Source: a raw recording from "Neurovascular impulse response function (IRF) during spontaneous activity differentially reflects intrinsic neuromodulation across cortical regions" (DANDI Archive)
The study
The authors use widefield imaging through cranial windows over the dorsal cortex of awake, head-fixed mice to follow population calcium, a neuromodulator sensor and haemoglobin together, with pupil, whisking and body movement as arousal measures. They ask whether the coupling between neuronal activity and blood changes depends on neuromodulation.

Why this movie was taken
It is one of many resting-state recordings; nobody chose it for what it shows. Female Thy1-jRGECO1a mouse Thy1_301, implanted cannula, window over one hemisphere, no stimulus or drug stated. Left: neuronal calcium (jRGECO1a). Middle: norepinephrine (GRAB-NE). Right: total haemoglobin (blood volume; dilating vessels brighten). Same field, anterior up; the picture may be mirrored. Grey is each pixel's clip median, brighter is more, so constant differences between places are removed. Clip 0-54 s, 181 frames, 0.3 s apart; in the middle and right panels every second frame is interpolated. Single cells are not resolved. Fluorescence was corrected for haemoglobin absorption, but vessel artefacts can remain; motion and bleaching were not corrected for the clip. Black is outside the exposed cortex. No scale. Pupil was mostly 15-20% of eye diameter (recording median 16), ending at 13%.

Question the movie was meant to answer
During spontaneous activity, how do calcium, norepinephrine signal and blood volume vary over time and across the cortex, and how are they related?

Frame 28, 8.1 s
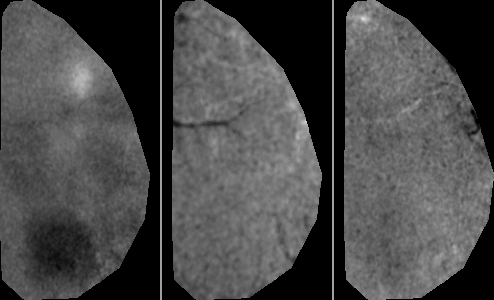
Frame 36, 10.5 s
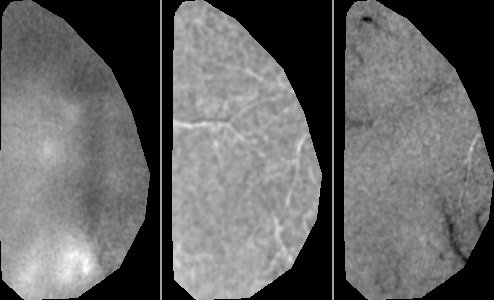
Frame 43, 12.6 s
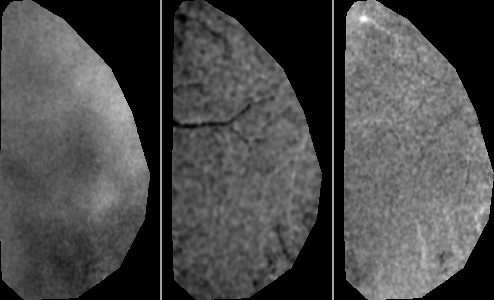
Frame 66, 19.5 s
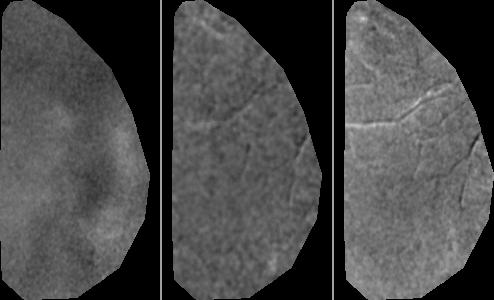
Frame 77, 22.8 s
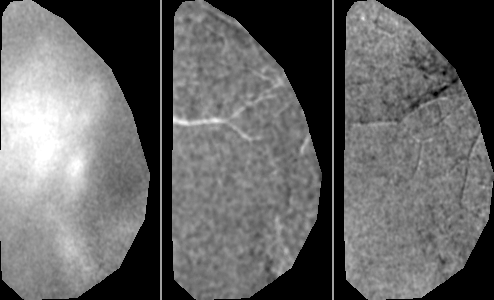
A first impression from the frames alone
Silences come as two fixed, sharply bounded cortical domains, like local off-periods in an awake, low-arousal mouse. Seen: a rounded posterior patch goes deeply silent in nearly the same place and shape at 8.1, 15.3, 19.8, 44.7 and 51.6 s. A second domain, lateral to frontal-lateral, does so at 15.3, 29.1, 33.9, 43.2 and 54.0 s. At 15.3 and 33.9 s both are silent while tissue between them is not. Inference: pyramidal activity seems to be withdrawn from whole areas, perhaps primary sensory areas, while border areas stay active. Known: local off-periods are described in drowsy or sleep-deprived awake animals, and thalamic relay cells could switch off one sensory area at a time. The pupil is small throughout (13-20%), so local drowsiness is plausible but not measured.

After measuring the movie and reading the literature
Quiet patches recur in two cortical regions
In one resting mouse, calcium dips keep returning to a patch at the back and a broad zone at the side of the cortex, but in this mouse those same places also light up most often, so the dips look like the low phase of regional fluctuations and are not shown to be local sleep-like silence.

The tests that would decide the interpretation, spikes or LFP, sleep scoring, absolute fluorescence and full-rate imaging, cannot be run on this clip. What follows concerns what is visible.

The drops are real: 10 of 10 named dips lie below the clip median, by 3.2-4.4% in the posterior patch and 1.8-4.2% in the lateral zone. At 15.3 and 33.9 s both are low while tissue between is near -0.8%. In other joint lows the tissue between is sometimes low too. The patches do not follow vessels, and posterior calcium leads blood volume by about 0.6 s; posterior GRAB does correlate with calcium (0.58), so some shared state or leak is possible.

"Two fixed domains" is half right. Of 158 dark patches, 143 fall in the two regions, but so do 139 of 196 bright ones. The posterior patch recurs within about 10 px; the lateral zone is elongated and its dark focus moves by tens of pixels.

In 3 of 3 movies of this mouse, places that go dark most are those that go bright most (0.83-0.86); in 2 of 2 other mice this is weak (0.27, 0.37), so I claim it for this mouse only. Darkest and brightest patterns here are near opposites, and surrogates with the same covariance give as many posterior dark patches. Two features go against a plain fluctuation: posterior dark patches are more fixed (main and 807, borderline 792, not 820) and a larger share are posterior. No separate silent level is clear.

Drowsiness is neither shown nor excluded. Posterior level follows pupil (0.71), but so does the global signal (0.73); local dark coverage has no reliable pupil relation in 4 of 4 movies and is no rarer in the large-pupil mouse.

Processing limits the reading. Median subtraction sets an arbitrary zero, clipping hides the floor, and keeping every third frame leaves most dips one sample long, so a 3-6 Hz or delta rhythm could alias into isolated dips. The clip is 54 s of a 600 s recording. None of these would create the spatial pattern; they could create its apparent timing and "depth".

Best reading: the low phase of regional spontaneous fluctuations, repeatable in place within this mouse (map r = 0.88 in 792, 0.63 in 807). The nearest opened paper reports whole-V1 5 Hz bouts in awake mice; regional calcium modes and local off-periods are also published. The source paper could not be found; its record does not mention this. Area names and neuronal cause are inferred.

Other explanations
1) Local OFF or down periods of whole sensory areas in drowsy wake, about 20%. The deciding tests (spikes or LFP, sleep scoring, absolute fluorescence, full-rate data) cannot be run here. For: posterior level follows pupil (rho 0.71, 0 of 24 shifts as large, detrended 0.61); raw posterior low fraction -0.60 with pupil and -0.73 with whisking; raw dark coverage falls with pupil in main (-0.60, 0 of 24 shifts) and 864 (-0.76, 0 of 24), less clearly in 792 and 820; fixed posterior position. Against: the global signal follows pupil equally (0.73); with frame median removed the posterior link is -0.33 (1 of 24 shifts as large; detrended -0.17) and lateral +0.34; local coverage v pupil is +0.24, -0.27, -0.29, +0.46, none beyond shifts in 4 of 4 movies; no clear low mode.
2) Aliased 3-6 Hz or delta rhythm: compatible with both readings. 40% of lateral and 29% of posterior power is above 0.6 Hz. Not testable at 3.3 Hz.
3) Haemodynamic, motion or crosstalk artefact, about 5-10%. Against: patches do not follow vessels, most last one frame, and posterior calcium leads blood volume by about 0.6 s (r = 0.40). For: vessel-edge lines in some calcium frames; GRAB correlation 0.58, which shared state or the published 3-9% jRGECO1a leak into the 470 nm channel could give; fall of 8.9% in 0.3 s in the lateral trace is fast for an indicator. Motion was not measured.
4) Display: median subtraction sets zero and clipping hides the floor, so absolute silence cannot be read; neither makes transient patches.

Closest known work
Nearest opened: PMC12894671 (passages): awake widefield voltage imaging; spontaneous 5 Hz bouts in V1 and retrosplenial cortex, not barrel or motor; in the visually evoked average each cycle has whole-V1 depolarisation then hyperpolarisation. Same: one area dipping as a whole at rest. Differs: voltage, V1 focus. 
PMC5648115 (passages): awake and anaesthetised Thy1-GCaMP6 widefield; delta-band calcium maps show network structure, more detailed when awake. Same: regional fast calcium modes. Differs: no catalogue of low patches in the passages read.
PMC7758730 (passages): widefield calcium checked against V1 spiking; 3-6 Hz fluctuations rise with disengagement, mostly global.
PMC4686423 (passages): TRN activation gives local slow waves with OFF periods in awake mice; reviews local OFF periods in low vigilance. Differs: induced, electrophysiology.
PMC12632314 (passages): induced local ON/OFF; cites spontaneous local sleep.
PMC5883328 (passages): arousal effects differ by area. PMC9722264 (passages): persistent v slow-wave states. PMC5444901 (search result only): up/down states in quiet wakefulness.
Left as new: only the description of where low patches recur in this mouse, and the tighter-than-surrogate posterior position.

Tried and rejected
Separate silent mode: none clear. Trough-triggered averages: no stereotyped burst-then-silence around posterior dips. Pupil dependence of local dark coverage: none beyond shifts in 4 of 4 movies. Steeper falls than rises in lateral cortex: step skew -0.73 in main but -0.03 without the three largest steps; -0.52 in 792 and +1.24 under blockade; one mouse, not pursued. First surrogate run was unclipped and its script crashed later; repeated with clipping. Its shallower observed dips (95th percentile 3.5 v 4.6%) may come from display clipping. Not run: motion estimate, surrogate for 864, full-rate analysis.

